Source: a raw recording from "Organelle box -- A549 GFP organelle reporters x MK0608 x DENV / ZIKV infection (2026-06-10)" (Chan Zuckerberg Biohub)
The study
Live human A549 lung adenocarcinoma cells carrying one GFP organelle marker and one mCherry virus reporter are imaged on a spinning-disk confocal, uninfected or infected with dengue or Zika virus, with the replication inhibitor MK-0608 or its solvent DMSO.

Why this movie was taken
It is one of 16 fields of the Zika virus plus DMSO (vehicle) condition, well C5; other wells are uninfected or drug-treated. Top left: GFP-TOMM20 (mitochondrial outer membrane). Top right: label-free phase, one plane. Bottom left: mCherry pAL17, a ZIKV translocation sensor; from general knowledge, such sensors are anchored in the endoplasmic reticulum and designed to move to the nucleus when cut by viral protease. Bottom right: merge, GFP green, mCherry magenta. Four frames, at 0, 6, 12 and 18 h after the first; filming began a few hours after virus was added (exact time and dose not given). 0.352 µm per pixel. GFP is a maximum projection that may miss part of the cell depth; gamma is 0.7 and bright parts can saturate. Bleaching, drift and focus are uncorrected, and cells can move, divide or detach unseen between frames.

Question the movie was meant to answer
Over 18 h, do the sensor's distribution, the mitochondrial network and the cells' appearance change in this virus-exposed, vehicle-treated well, and if so when and in which cells?

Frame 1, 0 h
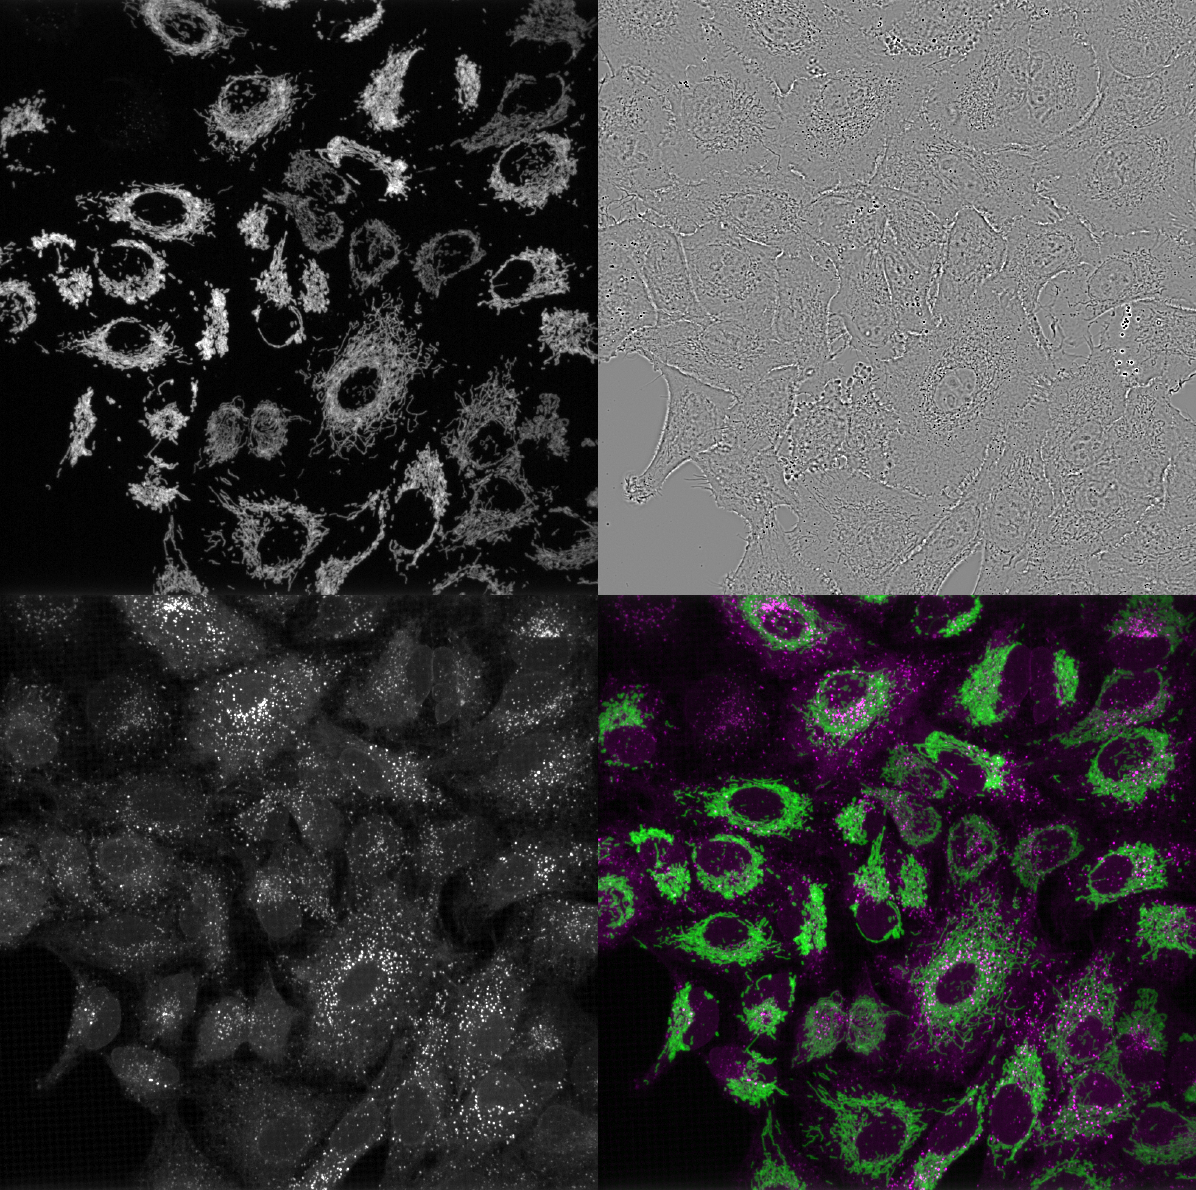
These A549 cells, epithelial-like lung carcinoma cells, have met Zika virus, but nothing here yet identifies which are infected. In known flavivirus biology, viral RNA is translated at the endoplasmic reticulum, where the NS2B-NS3 protease cuts the polyprotein and replication compartments form in remodelled membrane. The pAL17 sensor should exploit that cut: intact, it stays on the ER; cleaved, its mCherry fragment should enter the nucleus. TOMM20 follows the mitochondria, whose fusion and fission balance can shift during infection and antiviral signalling. DMSO leaves replication unblocked.

The cells look viable: they form a spread, nearly confluent sheet with one large open gap and no widespread rounding. Most mitochondria are tubular and wrap the nucleus, extending as long threads in the large central cell and packing into dense clusters beside the nucleus in others. A close pair of small cells with matching networks are probably recent daughters. Sensor appears as cytoplasmic haze with fine rims around several nuclei, as expected for a protein in the ER and its continuation, the nuclear envelope, plus bright puncta that may be lysosomal mCherry or aggregates. The large central cell's nucleus is darker than its cytoplasm (about 0.8 times), whereas several other nuclei carry faint, even signal. Uninfected cells of the same experiment look much the same, so this is probably baseline from uncleaved sensor or out-of-focus cytoplasm rather than early cleavage; later nuclear gain must still be judged cell by cell.

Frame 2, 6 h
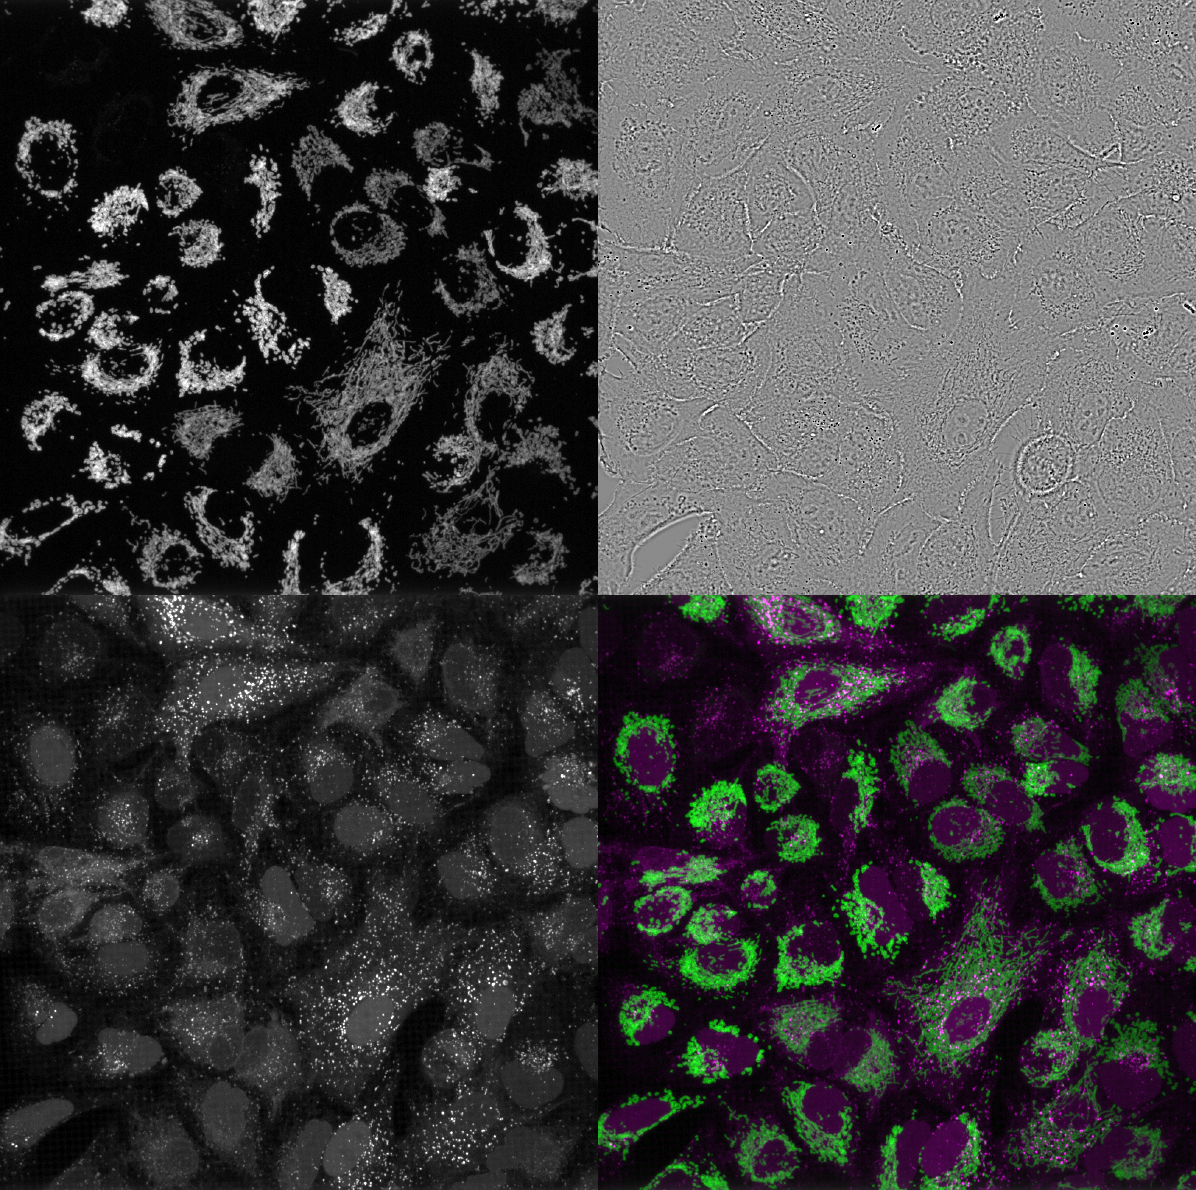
Viral protease has probably begun cutting pAL17 in many cells, releasing its mCherry fragment into the nucleus. The large central cell is the strongest evidence: its nucleus, darker than the cytoplasm at 0 h, now stands at about twice its surroundings, and two large cells near the top show a similar gain. Many other nuclei are now smooth, distinct ovals, though cell movement makes most hard to match to their starting state. Puncta persist, so that pool has not emptied. Uninfected fields, and infected fields given MK-0608, show no comparable gain at this time, which favours viral cleavage over a drift of the sensor itself.

Mitochondria have shortened into rods and dots in many cells, especially those with bright TOMM20, suggesting fission now outpaces fusion. The shift is still small across the field and the central cell keeps long threads despite its nuclear gain, so sensor entry does not require fragmentation. Uninfected fields show no clear shortening by now, so infection stress is the likelier driver, though crowding or TOMM20 level may decide which cells respond.

The sheet has nearly closed its gap by spreading or migration, as control sheets also do. One cell beside the large central cell has rounded up with a smooth outline and no distinct nucleus in the sensor channel, more like mitosis than injury; there is no widespread cell death.

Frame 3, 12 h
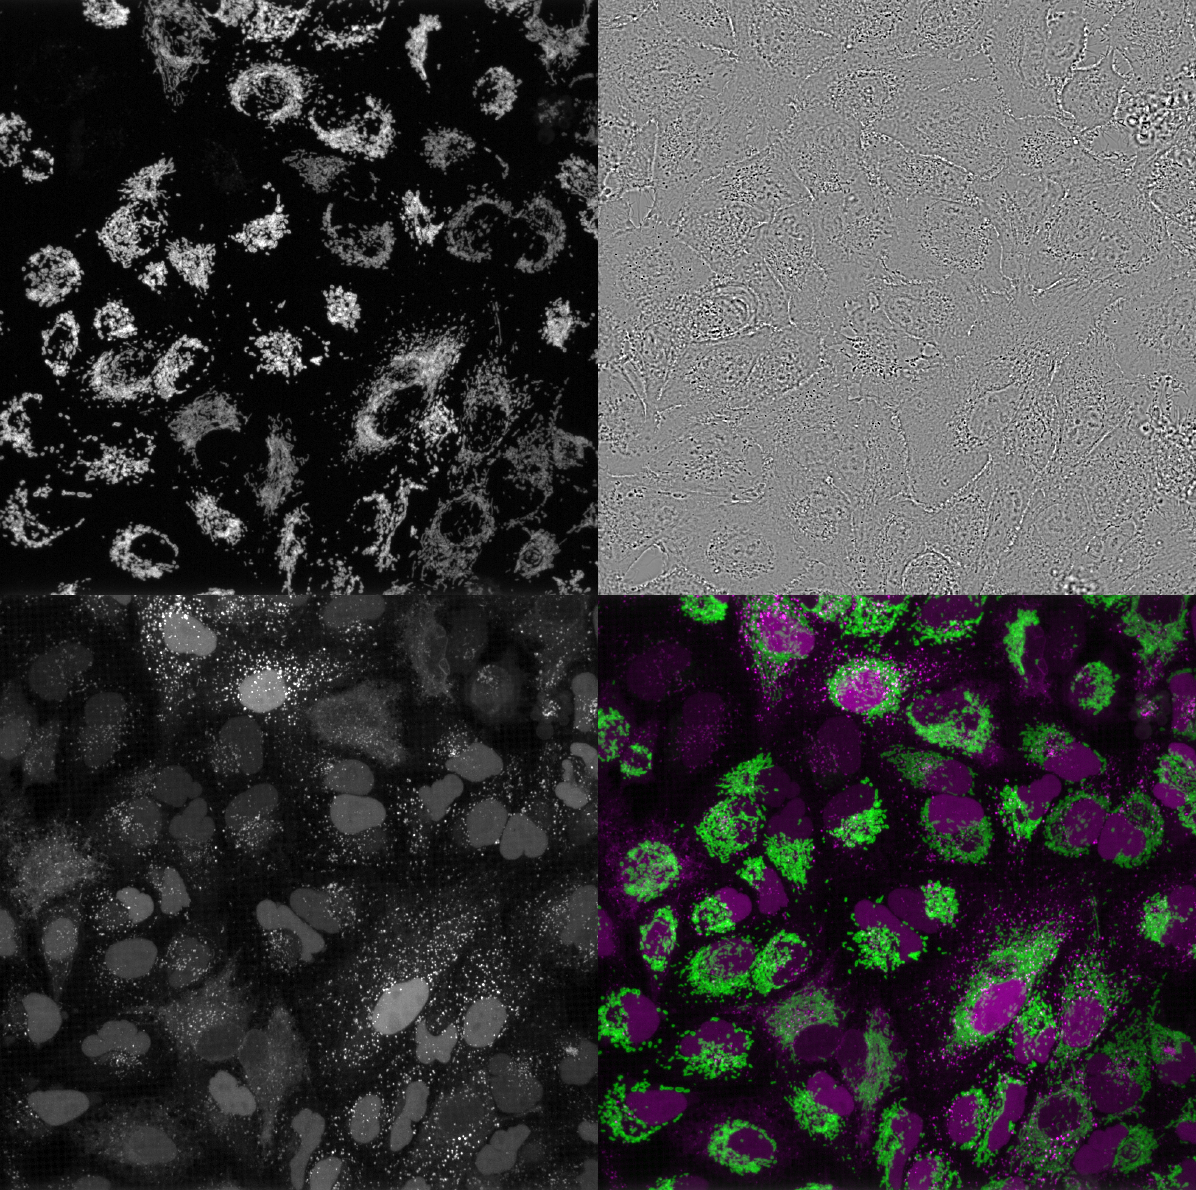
Sensor cleavage has probably gone further, but unevenly. The large central cell and two near the top now have nuclei roughly four to seven times brighter than their surroundings in mCherry, and many neighbours have crisp, moderately bright nuclei. A few cells still hold the sensor mainly in the cytoplasm, suggesting later or no infection; among them is an adjoining pair, with dense, filamentous mitochondria, that probably descends from the daughter pair at 0 h. Puncta persist even in the brightest cells.

The large central cell, apparently the same one, has lost its long threads: its mitochondria are now short and gathered in a crescent around the nucleus. Here nuclear entry came before fragmentation, fitting viral stress downstream of protease activity but not proving it. Connected mitochondrial length across the field has fallen by about a third since 0 h, while uninfected fields barely change. In other work Zika infection fragments mitochondria and lowers mitofusin 2 in neural cells (PMC7785723).

Many nuclei are now indented or lobed, some with mitochondria packed into the hollow. Zika replication compartments grow, merge and converge beside the nucleus in other cells (PMC10754076), so one could be pressing here; crowding could too.

Blebbed, rounded cells at the edge of the field, one with sensor in separate round fragments, look apoptotic, the first clear death here. The round cell seen at 6 h is gone, its fate unseen. Most of the sheet stays attached.

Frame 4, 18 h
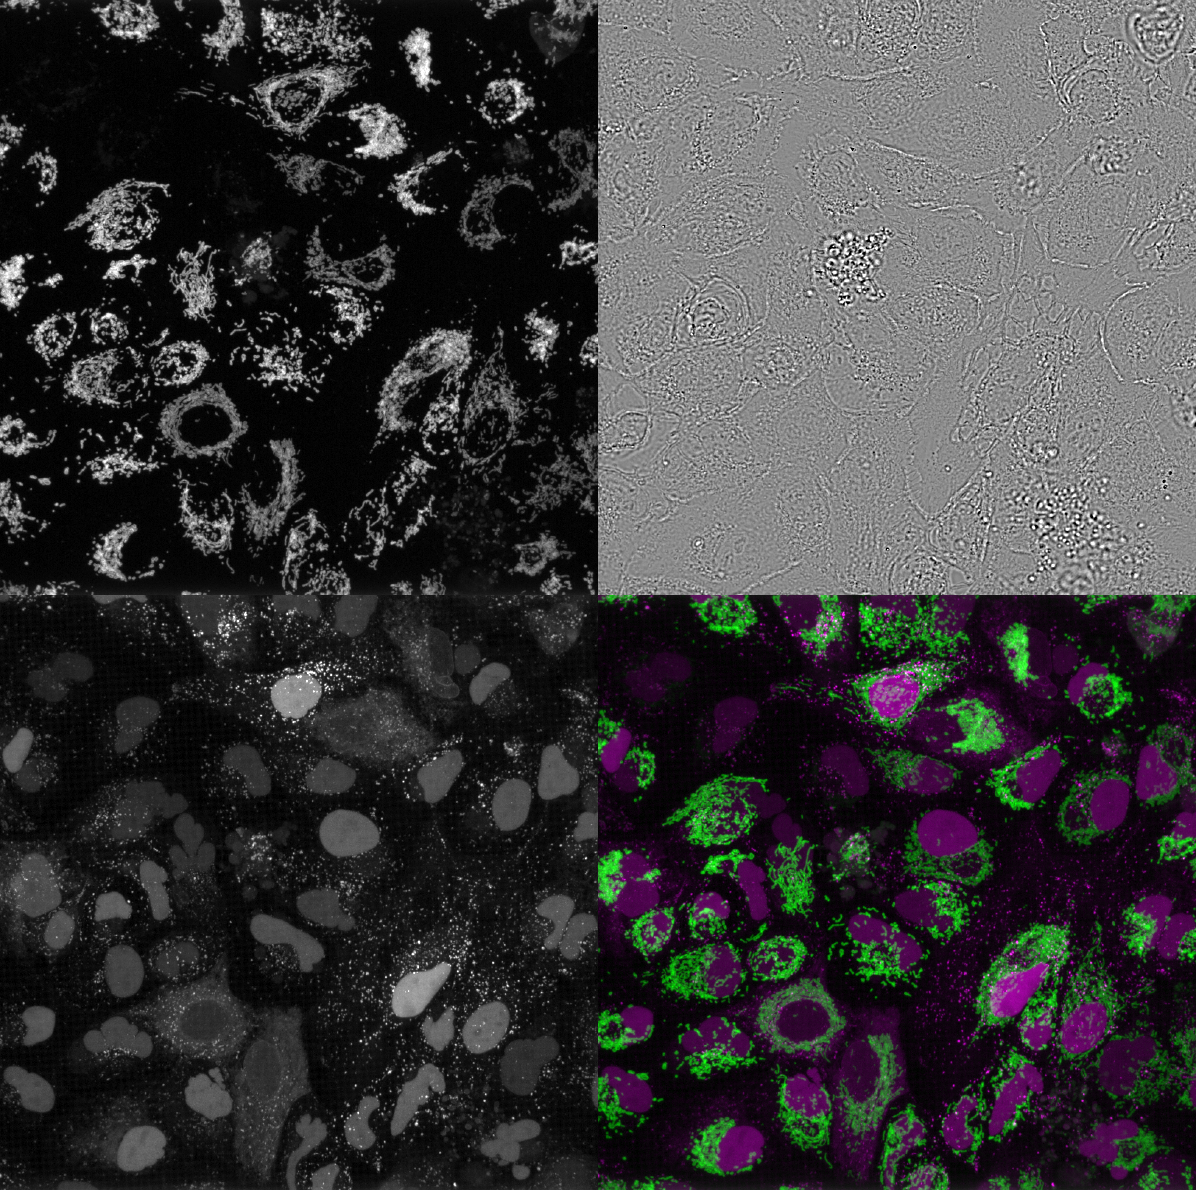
Sensor keeps leaving the cytoplasm for the nucleus, probably because cleavage continues and released mCherry is retained there. The large central cell and the bright cell near the top now have nuclei over ten times brighter than their surroundings, partly because cytoplasmic haze has thinned: its typical level across the field is about half that at 0 h, while it does not fall in uninfected fields, so bleaching alone is unlikely. Conversion is also still starting late: a cell at the lower left, only weakly nuclear at 12 h, has doubled its nuclear signal. A few neighbours look uncleaved. The adjoining pair in the lower left-centre keeps haze around darker nuclei, as does a cell near the top right with a rimmed, folded nucleus; another beside the bright upper cell stays hazy with no nucleus standing out. Infection or cleavage is therefore uneven.

Mitochondria stay short overall. A few cells show clear threads, including the bright upper cell, but that cell was largely tubular earlier too, and connected length across the field does not recover. The central cell's network stays short and compact while its thin margin retracts, leaving fibres in phase. Two cells with equally strong nuclear sensor thus keep different networks, so protease activity alone does not set fragmentation.

Many nuclei are deeply notched or lobed, fitting growing perinuclear compartments but not proving them; the folded nucleus of an uncleaved cell shows that lobing also occurs without sensor entry. Death spreads locally: a blebbed corpse lies mid-sheet, and vesicular debris with faint TOMM20 replaces an intact network at lower right. Most cells remain attached. Uninfected fields show neither the nuclear shift nor this debris, which makes a viral cause likely.

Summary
These A549 cells carry an ER-anchored sensor that should send mCherry to the nucleus once Zika protease cuts it; TOMM20 shows the mitochondria. At 0 h, the sensor was cytoplasmic haze, nuclear rims and puncta, with faint nuclear signal like that of uninfected cells, and mitochondria were mostly tubular. By 6 h, the large central cell's nucleus had gone from darker than its surroundings to about twice as bright, many other nuclei were distinct, and mitochondria in many cells had begun to shorten. By 12 h, the brightest nuclei were four to seven times brighter than their surroundings, the central cell's mitochondria had shortened and gathered beside the nucleus after sensor entry, many nuclei were dented and the first blebbed, dying cells appeared. By 18 h, the strongest nuclei exceeded tenfold, cytoplasmic haze had halved, mitochondria stayed short overall, many nuclei were lobed, and death remained local. A few cells stayed uncleaved. The likely sequence is protease activity, then mitochondrial shortening and nuclear reshaping, then some death, with large differences between cells.

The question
Largely answered. The sensor moves: nuclear gain is visible by 6 h and stronger at 12 and 18 h, most securely in the large central cell and the bright cell near the top. Gain is uneven, with an adjoining pair and two cells toward the top still uncleaved or nearly so at 18 h. Connected mitochondrial length falls by about a third by 12 h and does not recover by 18 h, though individual cells stay tubular. Nuclear denting and blebbing death are clear at 12 h and increase at 18 h, while most cells stay attached. Two uninfected fields show no nuclear shift and little mitochondrial change over 18 h. Two MK-0608-treated infected fields show few positive nuclei at 12 h and a weaker, patchy shift by 18 h, so the drug delays or reduces it rather than abolishing it. A second field of this well repeats the shift and the shortening, though less strongly. A viral cause is therefore well supported for the sensor, less so for mitochondria, nuclear shape and death. Six-hour gaps blur onset and identity, and these few fields come from one well per condition.

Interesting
1. The probable daughter pair from 0 h seems to become the two holdouts at lower left-centre, both uncleaved at 18 h with dense, filamentous mitochondria, while nearly all their neighbours converted. Sisters may share an inherited antiviral state, or simply escaped virus. Moderate confidence, because tracking has gaps. Test: frequent imaging with lineage tracking, then envelope or dsRNA staining and an interferon reporter.

2. Mitochondrial shape is not fixed by protease activity. The central cell and the bright upper cell reach equally strong nuclear sensor, yet one network collapses and the other stays tubular. Cells may differ in mitofusin loss, stress signalling or time since infection. Moderate confidence, from two cells. Test: relate network length to time since each cell's own sensor entry, with mitofusin 2 and DRP1 staining.

3. Cytoplasmic haze halves as nuclei brighten, while puncta fall by only about 15% in number. The haze is therefore the likelier cleavable ER pool, and the puncta may be mCherry held in lysosomes, out of the protease's reach. Moderate confidence, since focus varies and puncta can dim without vanishing. Test: LAMP1 and ER markers, plus a cleavage-resistant sensor.

